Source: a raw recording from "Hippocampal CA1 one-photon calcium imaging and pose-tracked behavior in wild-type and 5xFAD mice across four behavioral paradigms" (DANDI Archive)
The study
The collection covers open-field exploration and contextual fear learning, for asking how CA1 cells represent place, movement, objects and context across days; some paradigms also compare wild-type with 5xFAD mice and saline with MK-801.

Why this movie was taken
It is one of many recordings, not chosen for its content. Wild-type female H07 (7 months) freely explores a 44 x 44 cm arena with four fixed objects, day 1 of 4. Dorsal CA1 is imaged through a GRIN lens; GCaMP6s brightens as calcium rises in active neurons. Left: fluorescence, fixed contrast. Right: local dF/F above each pixel's 30th percentile, diffuse background removed, black 0 to white +8.8%; field-wide changes show only on the left. The excerpt, 0-59.43 s, starts 262 s into the session; 178 frames, each averaging 10 (about 0.34 s), so fast events are blurred. Pixels 2.12 µm. The authors' motion correction was applied; compression leaves blocky texture. The behaviour camera is not shown. Scored: object 1 at 30.4-31.0, 32.6-33.2, 57.7-58.3 s; object 2 at 34.1-34.7 s; object 3 at 0.0-1.8, 4.7-7.2, 18.8-19.5, 39.6-40.9, 45.6-48.3 s; rearing 12.9-14.1, 22.2-22.7 s.

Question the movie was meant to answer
Which CA1 cells change calcium, when, and is this related to place, locomotion, rearing or object visits?

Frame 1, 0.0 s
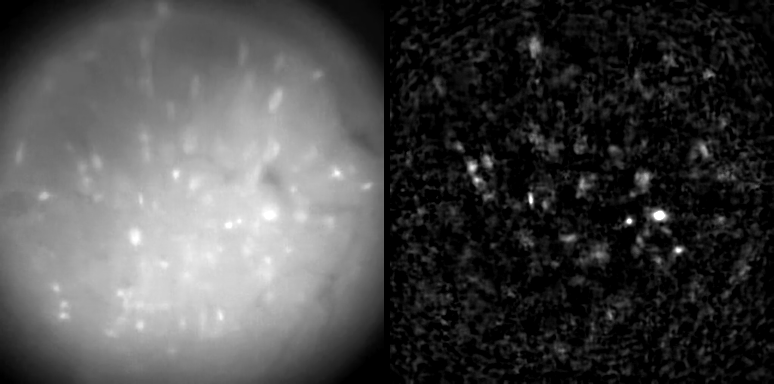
Dorsal CA1 pyramidal neurons sit in a thin, densely packed layer, excited by CA3 and entorhinal input and restrained by local interneurons. When a cell fires, particularly in bursts, calcium enters through voltage-gated channels and binds GCaMP6s, which brightens and then fades over a second or more, so the signal outlasts the spikes. In other work, many CA1 cells fire in place fields, some modulated by speed or objects, and only a small fraction are active at any one spot. This recording asks which cells respond as the mouse moves, rears and visits objects.

At this moment the mouse is scored at object 3, and activity is sparse. One soma beside the dark, probably vascular, shadow has strongly raised calcium, as do two smaller neighbours and a narrow profile farther away; a loose cluster on the far side of the field is more weakly raised. Broader, dim patches are probably out-of-focus cells or neuropil. Many spots bright in raw fluorescence are absent from dF/F, so those cells probably have high resting fluorescence or indicator content rather than a current transient. These signals may have begun before the excerpt, and one visit cannot separate object coding from place.

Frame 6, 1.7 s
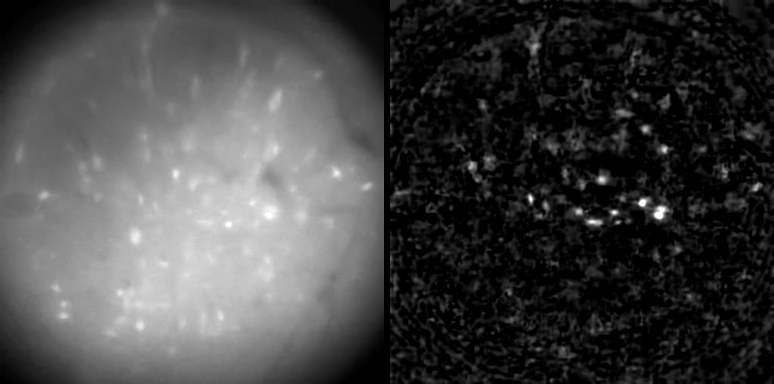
CA1 activity turns over while the mouse is still scored at object 3: one group of cells fades as others fire. The two small neighbours of the brightest soma and the far-side cluster lose signal over roughly a second, as expected when spiking stops and calcium is pumped out. Beyond the vascular shadow, a silent cell brightens by 0.3 s, peaks near 0.7 s and then dims, a fast rise and slower decay typical of a GCaMP6s burst response. A cell near it follows at about 1.0-1.3 s.

The brightest soma stays high and, from about 1.0-1.3 s, gains an adjoining second peak. This is probably an overlapping neighbour becoming active, since nearby cells do not shift. Several more profiles join beside it, including an elongated one at 1.7 s that could be a process or merged cells.

Staggered onsets within a single visit argue against one shared object signal across these cells. Changing position, head direction or movement around the object could drive them, but the frames cannot distinguish these.

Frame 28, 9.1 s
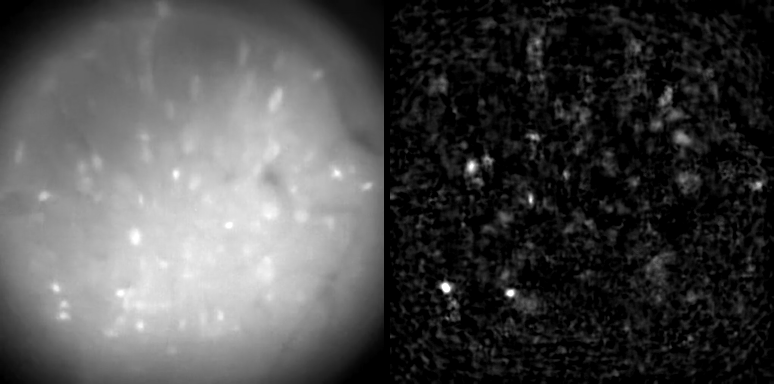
CA1 activity passes to a different set of cells, even though the mouse returns to object 3 (scored 4.7-7.2 s). The bright soma beside the vascular shadow stays near the display ceiling until about 4.7 s, then declines steadily, to about 60% of it at 6.7 s, and is almost gone by 8.4 s. It shows no fresh rise during contact, so it is not simply signalling object 3; a different approach side, heading or speed could explain that. A small neighbour just above it does flare briefly at 4.4-5.0 s, around contact onset.

Far from that group, one soma is silent at 4.0 s but strongly active by 5.4 s, and a second joins at 6.4-6.7 s, as the mouse moves from the wall into the centre zone (from 5.2 s). Both remain bright at 9.1 s, nearly 2 s after the scored visit. That persistence probably reflects continued or repeated bursting plus slow GCaMP6s decay, and could fit either a place field or an object-linked response. Other cells respond more briefly: a central group at 4.0 s and a cell beyond the shadow at 6.7 s.

By 9.1 s the diffuse raw fluorescence has also risen while recorded speed reaches about 13 cm/s. Neuropil activity linked to running could cause this, though blood-volume or focus changes could contribute.

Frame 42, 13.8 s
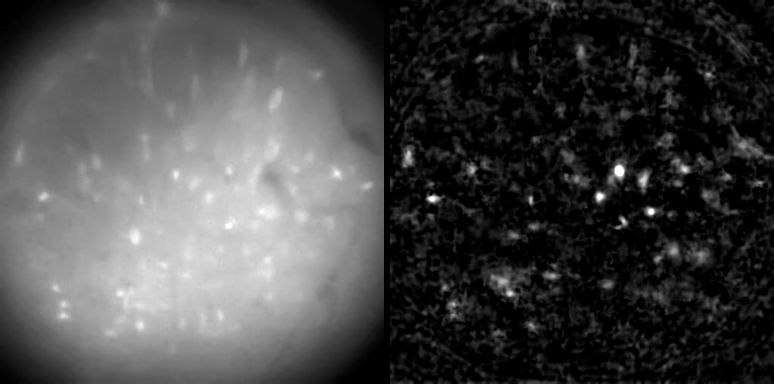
CA1 activity passes to a new group of cells as the mouse leaves the centre zone, reaches a corner (from 12.3 s) and rears (scored 12.9-14.1 s). The two persistent somata from the object 3 visit have weakened gradually by 12.1 s, consistent with reduced firing followed by calcium clearance. Another far-side soma, part of the loose cluster that was dim at the start, is strongly active from about 9.4 to 12.8 s and then loses its signal during the rear, so its firing fits the stretch before the corner. Other cells fire briefly in turn: a central elongated profile peaks near 11.4 s, and a cell beyond the vascular shadow is bright only near 12.1 s.

Beside the shadow, one soma is barely detectable at 12.8 s, strong by 13.1 s and the brightest in the field by 13.8 s, with two neighbours rising after it. These compact somata, also newly visible in raw fluorescence, are probably genuine transients. The timing fits a rearing-related response, but place, heading or a change in speed could explain it equally well; the 22.2 s rear offers a test.

Streaks along tissue edges and a crescent-shaped signal appear too, so slight residual brain motion or a focus shift may produce some weaker signals. Diffuse fluorescence has fallen back since 9.1 s as speed drops to about 4 cm/s.

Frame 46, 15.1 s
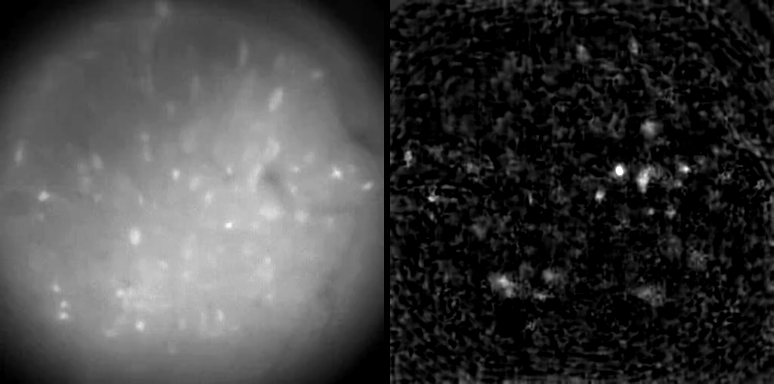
The cells recruited around the rear are now separating in time, as the mouse's scored rear ends at 14.1 s. The two compact neighbours of the strongest soma dim step by step, one to about half its displayed level by 15.1 s and the other by about a quarter. This fits firing that has stopped or slowed while calcium is cleared and GCaMP6s releases it. The strongest soma stays bright; it may still be bursting, or its transient may have been large enough that early decay is hidden at the display ceiling.

An elongated profile along the vascular shadow, already bright at 12.8 s as the rear began, dips by 14.1 s and strengthens again at 14.8 s, so it is not only a post-rear response. A blurred patch farther along emerges by 15.1 s, probably an out-of-focus cell or neuropil. The profile could be an active cell, but a small shift of the vessel edge could also brighten it.

The crescent and edge streaks fade with the rear's end, supporting their link to brain motion. Diffuse raw fluorescence falls further while the mouse moves slowly in the corner.

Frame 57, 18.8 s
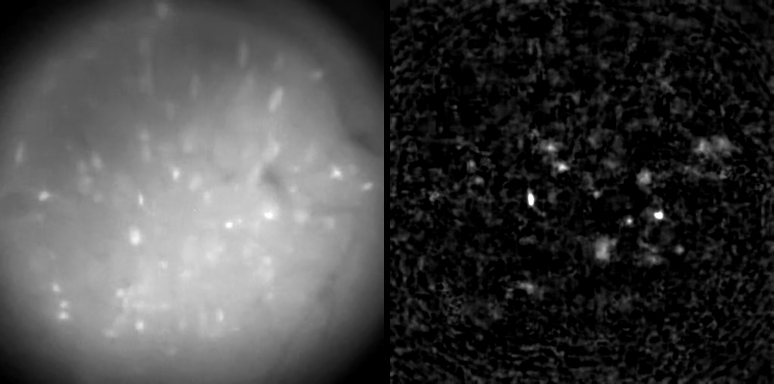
CA1 activity moves from the rear-associated cells back to cells seen during the first object 3 visit, as the mouse approaches object 3 again along the wall (scored from 18.8 s). The strongest rear-associated soma begins to dim near 16.5 s, is about half its displayed level by 17.5 s and is nearly gone by 18.8 s. This suggests its firing stopped or slowed soon after the rear, leaving a large calcium load to clear.

The narrow soma far from the vascular shadow, active for most of the excerpt so far and weak only around 14-15.4 s, jumps back up at 15.8 s and stays high, implying renewed bursting. A faint thread at its lower end may be a dendrite. A second cell beside the persistently bright central one rises with it and slowly fades. The two small neighbours of the first visit then return, at 16.1 and 16.5 s, and the bright soma just below the shadow follows between 17.5 and 18.1 s. At the start of the excerpt the same two were already fading while that soma stayed high, so the three cells may be firing in a similar order.

This return starts nearly 3 s before scored contact, so it fits approach or a route past object 3 better than contact itself. The profile along the shadow outlasts the motion streaks, making a purely motion-driven signal less likely.

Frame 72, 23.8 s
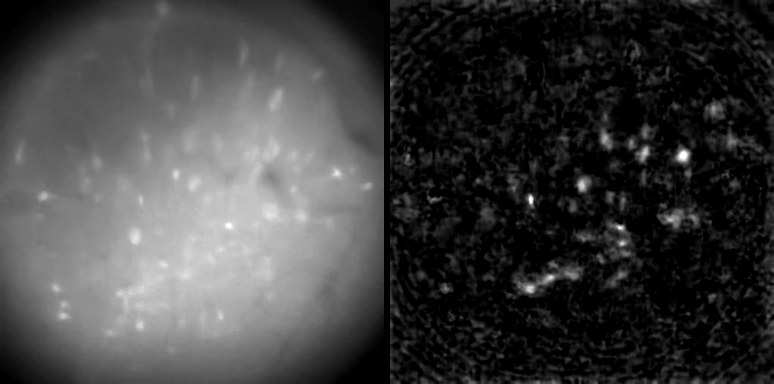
CA1 activity shifts again as the mouse leaves object 3, crosses to a corner and rears (scored 22.2-22.7 s), but the rear brings no single dominant soma at its onset, unlike the first. The soma just below the vascular shadow fades in steps from 18.8 s, even during scored contact, and is weak by 21.5 s. That fits firing tied to approach or position more than to touching the object. The narrow soma stays strong until about 23.5 s, then dims, so its bursting probably slows.

A compact soma close to the first rear's dominant cell, but not at the same position, fires at 20.8-21.8 s and fades as the rear begins. A distant soma is also already active by 21.5 s. A broad patch beside the shadow peaks near 22.8 s. Two compact somata come on after the rear: one beyond the shadow is strong by 23.5 s, and one nearer the centre appears at 23.8 s. Late onset fits a new place, heading or locomotion after rearing; this is weak evidence against a consistent rearing response. A crescent around a persistently bright cell suggests brain motion, so the weaker signals near the rear are uncertain.

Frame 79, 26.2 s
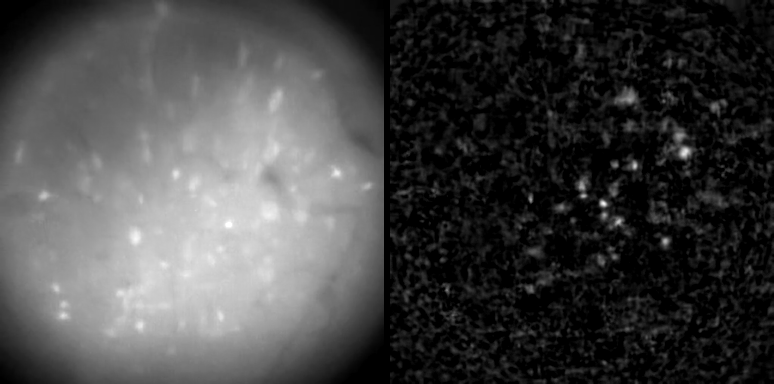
CA1 activity continues to turn over after the rear, with no scored visit or rear to account for it. The narrow soma fades to a faint remnant, and the elongated cluster farther from the vascular shadow is nearly gone by 26.2 s, consistent with reduced firing and calcium clearance. The soma beyond the shadow stays bright throughout, so repeated bursting probably sustains it.

As the broad patch beside the shadow fades, a compact soma near it appears at 24.2 s, is strong by 24.8 s, then slowly dims. A diffuse distant patch is established by 25.5 s, and two small cells brighten clearly only at 26.2 s. These staggered onsets would suit a changing position, heading or speed.

The arc around the persistently bright central cell probably reflects brain motion; the second peak below the nearby soma could be a neighbour or an edge shift. Diffuse raw fluorescence rises again without matching widespread local transients, so neuropil, blood volume or focus may contribute.

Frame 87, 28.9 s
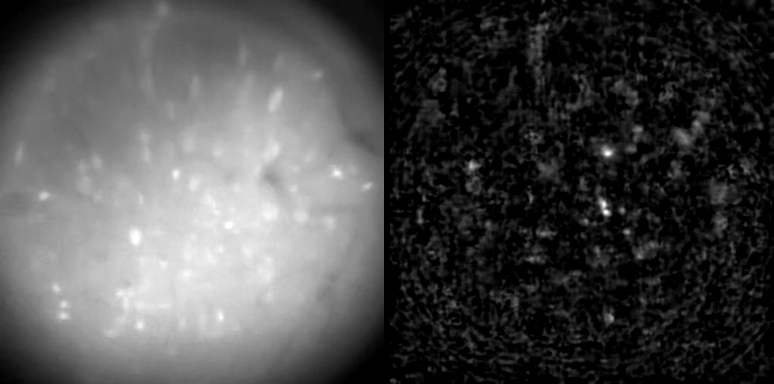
CA1 activity keeps changing hands as the mouse runs along the wall with no scored rear or object visit, so the turnover more likely follows position, heading or speed. The soma beyond the vascular shadow finally dims, nearly vanishing by 27.5 s, which suggests its sustained bursting has ended. A small cell above the shadow that began at 26.2 s fades after 26.5 s, while a brighter neighbour, silent at 26.2 s, starts at 26.5 s, peaks near 26.9 s and is weak by 28.5 s. A broad patch past the shadow strengthens from 26.5 to 27.9 s, probably from out-of-focus cells or neuropil.

Below the central pair, a soma fires at 27.2 s and peaks near 27.5 s before fading. Within the pair, the lower member strengthens until it rivals the upper at 28.5 s, making a separate active neighbour more likely than an edge shift.

A soma barely detectable at 28.5 s is among the field's strongest at 28.9 s, consistent with a sudden burst. It precedes the object 1 visit by 1.5 s, so approach coding is only a possibility. Diffuse raw fluorescence dips near 27.2-27.5 s, then rises by 28.9 s as recorded speed climbs to about 14 cm/s.

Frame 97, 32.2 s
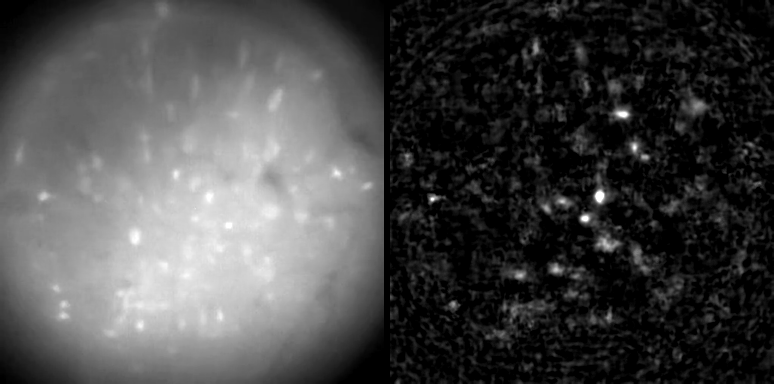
CA1 activity is modest and scattered during the object 1 visit (scored 30.4-31.0 s), then a compact group of cells fires almost together just after it. The soma that burst at 28.9 s dims by 29.9 s but brightens again at 30.2-30.6 s, with dimmer neighbours, and is weak by 31.2 s. It therefore spans contact onset, which fits approach or place as well as contact. The central pair fades more slowly and is nearly gone by 31.2 s. Around contact, several modest signals rise near the vascular shadow, followed by broader ones farther away at 31.2-31.6 s, probably partly out-of-focus cells or neuropil.

Between 31.6 and 32.2 s, three compact profiles become very bright, with a weaker pair between two of them. The brightest soma, close to the earlier pair, also appears in raw fluorescence, so brain motion alone is unlikely. It occupies the same position as one of the cells recruited around the first rear, so that response was not specific to rearing. Such a sharp rise suggests bursting under shared input. The mouse is still moving, at about 7-8 cm/s, which makes a sharp-wave ripple less likely. The burst follows one object 1 visit and precedes the next (32.6 s) by 0.4 s, so re-approach, heading or speed could all explain it. Diffuse raw fluorescence does not rise as these cells brighten, so they are not following a field-wide increase.

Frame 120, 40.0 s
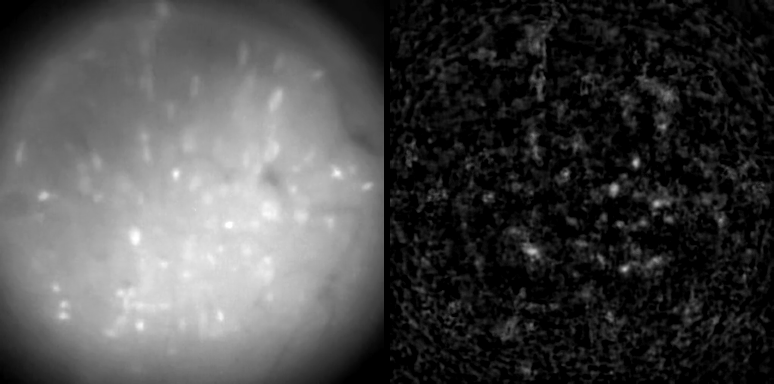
CA1 activity drops from a brief, near-synchronous burst to sparse, weaker firing as the mouse leaves object 1 (scored 32.6-33.2 s) and visits object 2 (34.1-34.7 s). The brightest soma of that burst declines from about 33.6 s, is near half its displayed level at 34.9 s and almost gone by 36.3 s, and has also dimmed in raw fluorescence. This supports a genuine transient, followed by reduced firing and calcium clearance. No soma as strong as that burst's brightest follows object 2, but two modest central cells peak at 35.3-35.6 s, within 1 s of leaving, so a weak response to that visit or place remains possible.

At 36.6 s, with no scored visit, a small central cell fires abruptly and then stays weakly active. A soma beyond the vascular shadow brightens from 36.9 s, peaks near 37.3 s, is still raised at 38.6 s and nearly gone at 40.0 s. Place, heading or speed could drive these. Object 3 contact has just begun (39.6 s) without a dominant soma, unlike the first visit, so object identity alone again seems insufficient.

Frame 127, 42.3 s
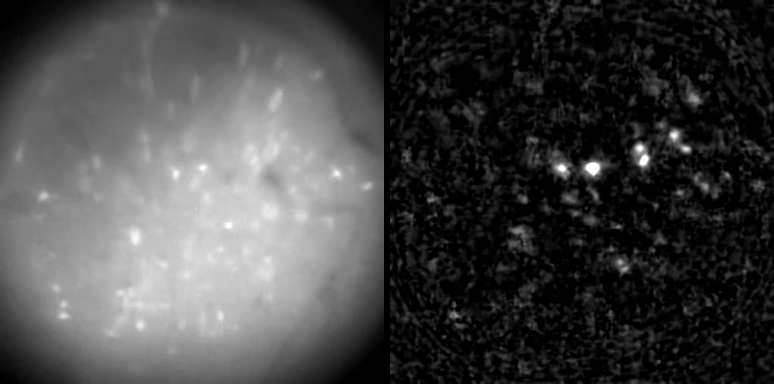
CA1 stays quiet through the object 3 visit (ending at 40.9 s), then recruits a compact group of cells in quick succession about 1 s after it. The weak central cells and the cell farther from the vascular shadow fade by 41.6 s, consistent with little sustained firing. A small, compact profile below them peaks near 40.6 s and dims by 42.0 s.

Between 41.6 and 42.0 s, one soma goes from silent to the brightest in the field, and a neighbour rises with it. By 42.3 s a tight pair beside the shadow and two smaller cells beyond it join. The brightest soma is also newly visible in raw fluorescence while the diffuse signal falls slightly, supporting a true burst. Its neighbour lies against the edge of the persistently bright central cell, but the tissue barely shifts, so it is probably a separate cell, apparently the one active at 15.8-19 s. The lower member of the pair matches the soma that peaked near 26.9 s, also by a wall.

This resembles the clustered burst after object 1, weakening any single-object explanation. Here, however, the mouse is coming to a near stop by the wall: recorded speed drops from about 8 to 1 cm/s. A sharp-wave ripple is therefore possible, but CA1 cells can also synchronise outside ripples in both running and stopped mice [PMC12517686], and the frames cannot tell.

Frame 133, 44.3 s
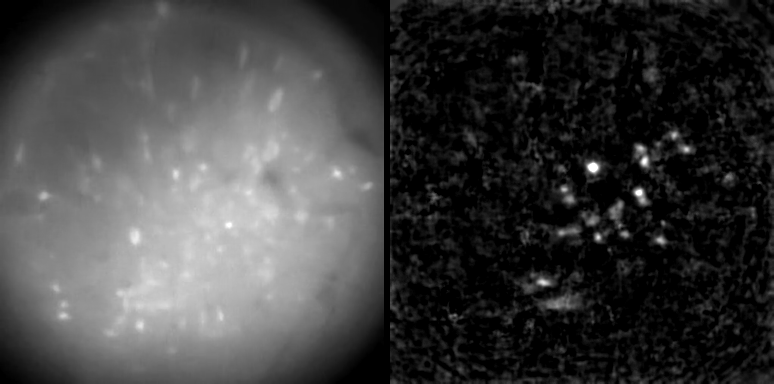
CA1 activity spreads from the initial burst into a second, staggered group of cells, still between scored object 3 visits and while the mouse is almost still by the wall (about 1 cm/s at 42-44 s). The tight pair beside the vascular shadow peaks near 42.6 s and then dims gradually, while the first burst's brightest soma remains high and shrinks only slowly, suggesting a large calcium load or further spikes. Its neighbour at the persistently bright central cell is weaker by 43.3 s and faint by 43.6 s.

Below the pair, a weak spot at 42.6 s grows into a bright doublet by 43.3-43.6 s, probably two touching cells; its lower member fades first. Several small cells join around 43.0-43.3 s, along with a more distant soma, and another becomes clear at 43.6 s.

These onsets span more than a second, so one sharp-wave ripple, typically about 0.1 s, would not explain the whole sequence. With so little movement, a change of place is also an unlikely driver; repeated ripples, a turn of the head or other input during the pause could do it. Object 3 is visited again at 45.6 s, so preparation to re-approach is possible. Edge streaks at 43.6-44.0 s suggest brain motion, making the weakest elongated signals uncertain.

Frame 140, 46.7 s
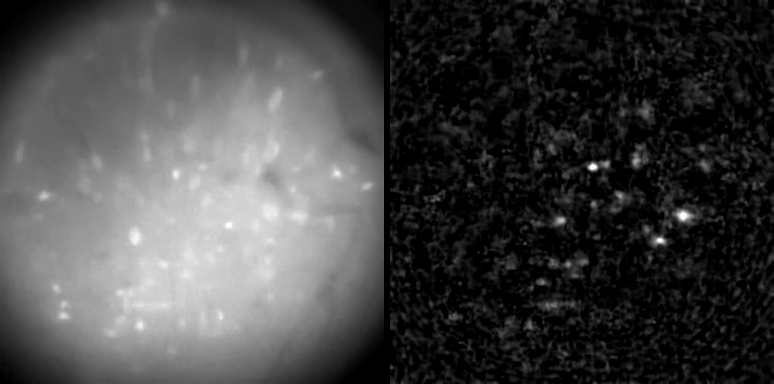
CA1 activity passes from the earlier, spread-out cluster to a few cells as the mouse returns to object 3 (scored from 45.6 s). The long-lasting brightest soma swells slightly at 44.7 s before shrinking, which supports extra spikes rather than decay alone. A touching profile, probably a neighbour, is strong by 45.0 s, stays so to 45.7 s and then fades faster. The doublet and the tight pair beside the vascular shadow weaken mostly before contact, so their firing belongs to the inter-visit period or approach.

Below them, a small cell already active at 44.3 s strengthens by 45.0-45.7 s and stays raised, so its response began before contact. By contrast, a nearby soma is barely detectable at 45.7 s but is among the strongest in the field from 46.0 s, and a weaker, distant cell joins from 46.3 s. The soma's onset fits contact, but position could also explain it, since the mouse is passing from the wall into the centre zone (46.3 s). Slowing is unlikely, because recorded speed is rising gently, from about 1 to 3 to 5 cm/s. Diffuse raw fluorescence rises as local activity thins, so it does not simply track these somata.

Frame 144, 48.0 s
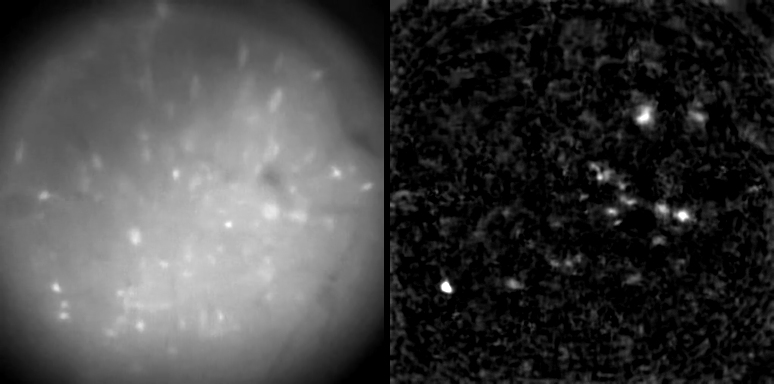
CA1 activity changes hands within a single object 3 contact (scored to 48.3 s), so most of these cells do not simply signal that the mouse is touching the object. The soma that became strong near contact onset stays bright throughout, implying continued bursting. It remains compatible with contact or place, while the small cell below it fades, consistent with reduced firing and calcium clearance.

Above the vascular shadow, a broad profile builds from 47.0 s and a second joins at 47.7 s; their blurred outlines suggest out-of-focus cells. In the central pair, signal passes from one member to its neighbour around 47.3 s. Nearby somata hold position, so this is probably two cells firing in turn.

On the far side of the field, a soma goes from barely detectable at 47.3 s to the strongest at 47.7 s, with a matching rise in raw fluorescence, supporting a genuine burst. It is the same soma that came on at 6.4-6.7 s. Both times it starts about 2 s into a long object 3 contact, just after the mouse has entered the centre zone, and it stayed silent in the three shorter visits. It may mark a place or heading reached from object 3, or a late phase of a long contact. Its companion from the first episode does not return here. Edge streaks at 47.7 s make the thin signal beside the persistently bright cell doubtful.

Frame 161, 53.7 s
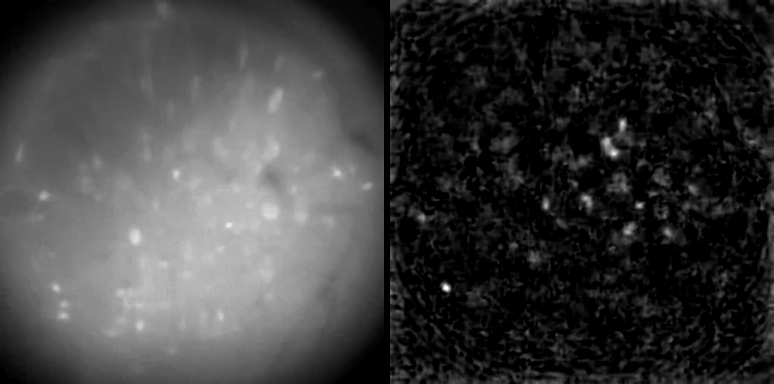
CA1 activity thins after the mouse leaves object 3 (scored to 48.3 s), and a modest new group of cells takes over with no scored visit. The soma that became strong near contact onset dims by 49.0 s and fades over the next 2-3 s. This timing still fits contact, but leaving the place would do the same; recorded speed changes little, from about 5 to 7 cm/s. The broad profiles above the vascular shadow also fade gradually, and one small cell fires only briefly around 49.0-50.0 s.

The far-side soma instead stays bright through 53.7 s, shrinking only late, while the mouse remains in the centre zone. In its first episode it also outlasted the object 3 visit while the mouse was in the centre, although the mouse then ran faster. More than 5 s of signal suggests repeated bursting, which weakens a brief departure response and favours a place or direction reached after object 3.

Between 51.0 and 51.7 s, a soma above the shadow becomes bright, with another beyond the shadow that is weak again by 52.7 s. The first dims more slowly and gains an adjoining profile by 53.7 s, probably a neighbour; several weaker cells join. Diffuse raw fluorescence rises at 49.0 s but is lower by 53.7 s, as speed drops to about 2 cm/s, without following these cells.

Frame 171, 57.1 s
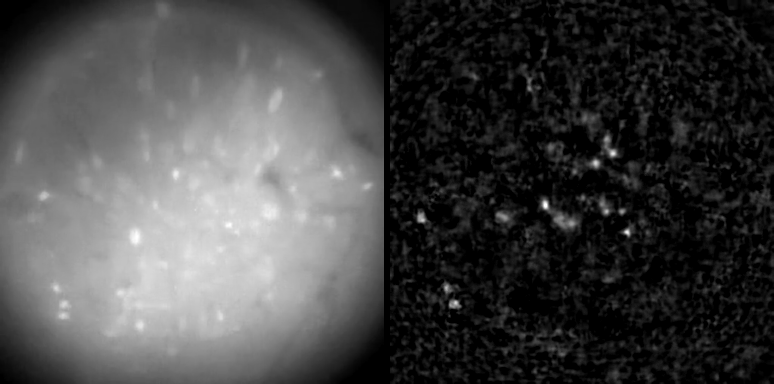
CA1 activity becomes concentrated in one close pair of cells, then passes to smaller neighbours before the next object 1 visit (scored from 57.7 s). The pair above the vascular shadow, already active at 53.7 s, brightens from 54.4 s, while the mouse is almost still (about 2 cm/s). It stays high until about 56 s and then fades over the next 1-2 s, consistent with renewed bursting followed by calcium clearance. The lower member outlasts the upper, supporting two adjoining cells rather than one. A profile below them is brightest at 54.7 s.

At 55.4-55.7 s, as the mouse starts to move along a wall, two compact somata nearer the centre become strong, and both dim by 57.1 s. They match the lower member of the central pair and the soma below it that fired at 27.2-29.5 s. On both occasions they precede an object 1 visit by about 1-3 s while the mouse is by a wall. This fits a place, heading or approach route leading to object 1 rather than contact, although they did not fire again before the quick return at 32.6 s.

A narrow central cell stays raised throughout. The long-lasting far-side soma finally weakens as a signal appears beside it at 57.1 s, possibly a neighbour. Diffuse raw fluorescence rises markedly as speed climbs to about 9 cm/s, while these somatic signals fade, so their summed activity does not explain it.

